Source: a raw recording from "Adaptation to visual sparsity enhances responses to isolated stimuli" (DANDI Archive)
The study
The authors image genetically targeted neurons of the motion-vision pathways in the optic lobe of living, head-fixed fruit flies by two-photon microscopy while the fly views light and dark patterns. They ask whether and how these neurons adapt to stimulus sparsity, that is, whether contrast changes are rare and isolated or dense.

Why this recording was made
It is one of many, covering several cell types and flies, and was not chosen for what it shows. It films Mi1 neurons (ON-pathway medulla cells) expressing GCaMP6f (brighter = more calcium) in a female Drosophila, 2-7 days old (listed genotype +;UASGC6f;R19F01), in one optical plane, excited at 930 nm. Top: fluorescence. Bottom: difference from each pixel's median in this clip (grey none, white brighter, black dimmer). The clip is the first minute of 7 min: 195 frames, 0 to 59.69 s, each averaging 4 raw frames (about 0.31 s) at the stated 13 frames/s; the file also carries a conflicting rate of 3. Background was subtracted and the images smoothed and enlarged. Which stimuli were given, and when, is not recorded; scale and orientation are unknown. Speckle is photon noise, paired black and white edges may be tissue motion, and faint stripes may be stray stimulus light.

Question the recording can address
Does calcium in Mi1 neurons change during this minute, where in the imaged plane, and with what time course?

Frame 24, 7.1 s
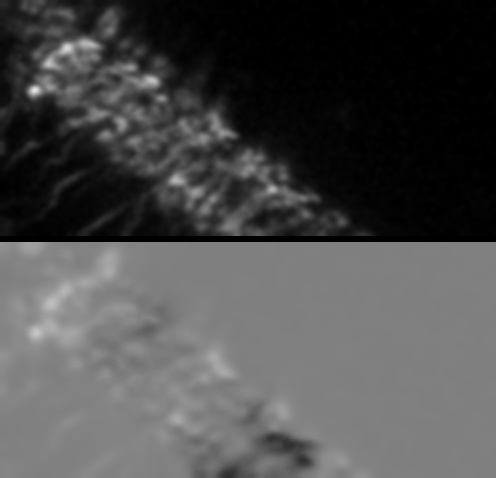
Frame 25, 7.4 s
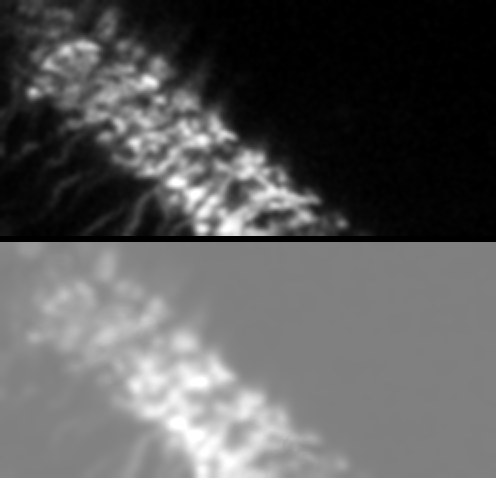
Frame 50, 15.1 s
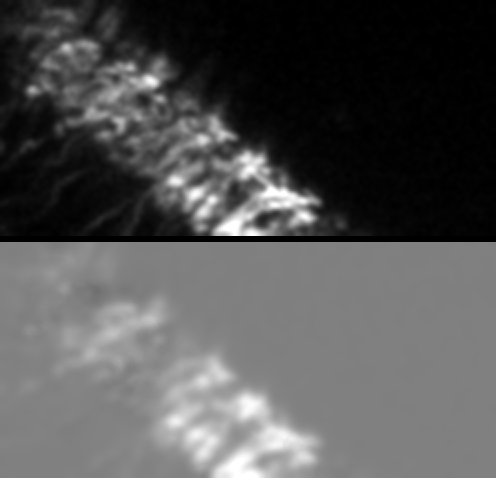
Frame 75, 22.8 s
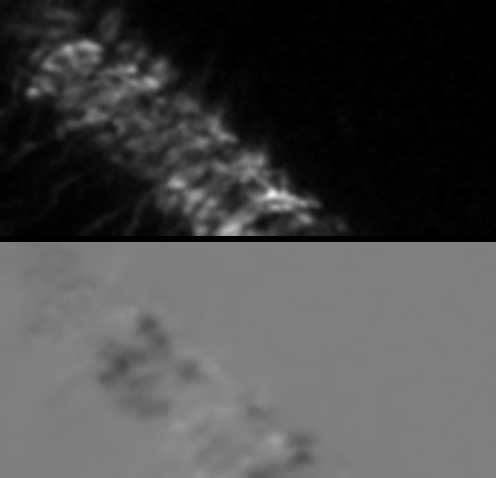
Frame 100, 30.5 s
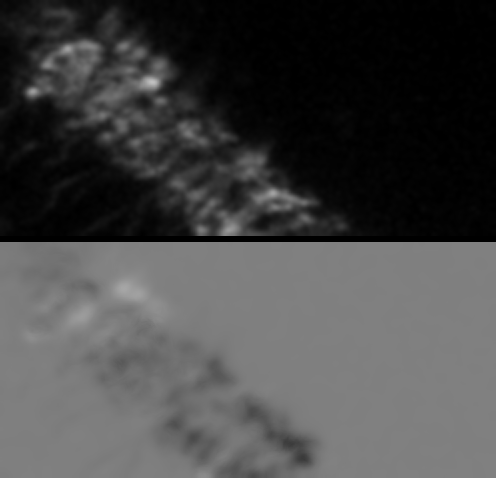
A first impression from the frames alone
The nine sweeps look like a repeating set of four, with a cycle of about 24 s. The notes describe simple alternation every 6 s, but surges four apart match better than surges two apart. Surges at 7.4, 31.7 and 56.0 s look nearly alike: the compact group joins or leads, mid-band dominates, and the tip is deeply low just beforehand. Those at 20.0 and 44.0 s run in the same nominal direction, but the compact group is at or below its median while the tip end is very strong (20.3, 44.3 s). Among tip-first surges, 13.2 and 37.5 s begin with a strong tip surge, whereas 25.5 and 49.8 s give a weaker tip and a relatively strong compact group. From the listed times, every fourth-surge interval is 24.0 to 24.3 s, while neighbouring intervals vary from 5.5 to 6.8 s. A programme of four distinct stimuli, such as edges in four directions, would explain this; the stimulus identity is a guess.

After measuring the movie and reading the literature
Visual sweeps that may repeat in fours
In one fly, nine waves of calcium crossed visual neurons about every six seconds and their arrival times repeated every fourth wave, about 24.3 seconds apart; a second fly shows nine waves at almost the same moments, so the visual display almost certainly sets the rhythm, but that second fly shows no need for more than two alternating displays.

The tests that would decide this, the stimulus log and the remaining six minutes, are not available, and one test that first seemed to support a four-part cycle failed its control. Surges four apart are 79 displayed frames apart, and surges two apart 39.5. Simulated strict alternation of two sweeps, averaged as this movie was, makes fourth neighbours look more alike in 84% of runs at the best attainable permutation score. The greater likeness of maps four apart, though present (0.53 against 0.27), is therefore not evidence for four stimuli.

What survives is timing, in one fly. Mi1 cells sit one per column and respond to brightening, so a bright edge should light successive columns in order. Nine waves cross the band about every six seconds. Their onsets repeat four waves apart within 0.15 s in 5 of 5 pairs, while the seven intervals two waves apart spread from 11.89 to 12.42 s. None of 300 two-sweep simulations gave such a spread. The order of columns also differs: one type travels from compact group to tip (3 of 3), one the reverse (2 of 2), one leaves the most compact bins nearly silent (2 of 2), and one begins at both ends (2 of 2). The last corrects the first reader, who called it tip-first; its profile is the least repeatable. Amplitude maps, integrated profiles and pixelwise latency ranks lean the same way without being decisive (p 0.067, 0.067 and 0.17).

The surges themselves are almost certainly imposed by the display. A second Mi1 recording, from another subject, has 9 of 9 waves about 0.3-0.65 s earlier on the same clock. Four other movies, apparently given other programmes, lack the 24.3 s lag. Tissue shifts are small.

The second fly does not confirm the set of four. Its onsets two waves apart vary by only 0.04 s SD, and four classes add nothing significant in profile, onset or integrated response. A differently placed plane might see two directions alike, but that is inference. I put four distinct items at about 70% and two alternating items at about 26%. Moving edges in four directions are a plausible, untested identity.

The source paper was not found in PMC. The nearest paper opened, PMC13211874, starts its T4/T5 sessions with edges moving in four directions, so such a programme would be ordinary. Nothing here is a new property of Mi1, and interest is low.

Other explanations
1) Two sweeps alternating every 12.15 s, with half-frame sampling making fourth neighbours look more alike (about 26%, including slow adaptation). For: it reproduces the map result in 84% of simulations, and rec 806 fits it. Against: it does not reproduce the onset spread here (0 of 300). The simulation had additive noise and no adaptation or changing baseline, so a history effect is not excluded.
2) Spontaneous rhythm (<2%). Against: 9 of 9 surges nearly coincide in two subjects.
3) Motion, laser or frame-timing artefact of the surges themselves (<2%). Against: shifts SD 0.6-1.1 display px, max 4.3, rises of 0.2-1.9 dF/F in nearly all surge-bin pairs, and ordered travel along the band.
4) Chance in a pattern picked from the same minute: not well excluded by permutation, since only 60 relabellings exist (minimum p 0.033) and tests share the same nine surges.

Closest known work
PMC13211874 (opened at passages) is nearest: GCaMP6f two-photon imaging of Mi1, transient rises to light onset, and T4/T5 sessions that always begin with ON and OFF edges moving in four directions at 20 deg/s. Same: indicator, cell type, and a four-direction edge programme as routine. Differs: the programme is stated for T4/T5 and in another study; no plane-wide 24.3 s cycle is reported in the passages read.
PMC10256145 (opened at passages): Mi1 GCaMP6f responses to luminance steps. Differs: steps at the receptive-field centre, no sweeps.
PMC8371135 and PMC5435463: seen in search listings only, not opened.
Left as new: only an estimate of this recording's undocumented stimulus schedule, not a property of Mi1.

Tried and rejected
Map similarity and its permutation test as evidence for four items: rejected, since a two-sweep simulation with the same averaging passes it in 84% of runs. Peak-amplitude maps (p 0.067), pixelwise latency ranks (p 0.17) and integrated profiles (p 0.067): each inconclusive. Linear plane fits for class 3, which is not monotonic. Proving cardinal directions from mirror-image profiles: confounded by alternation. First pass on rec 863 failed on empty bins and was redone.

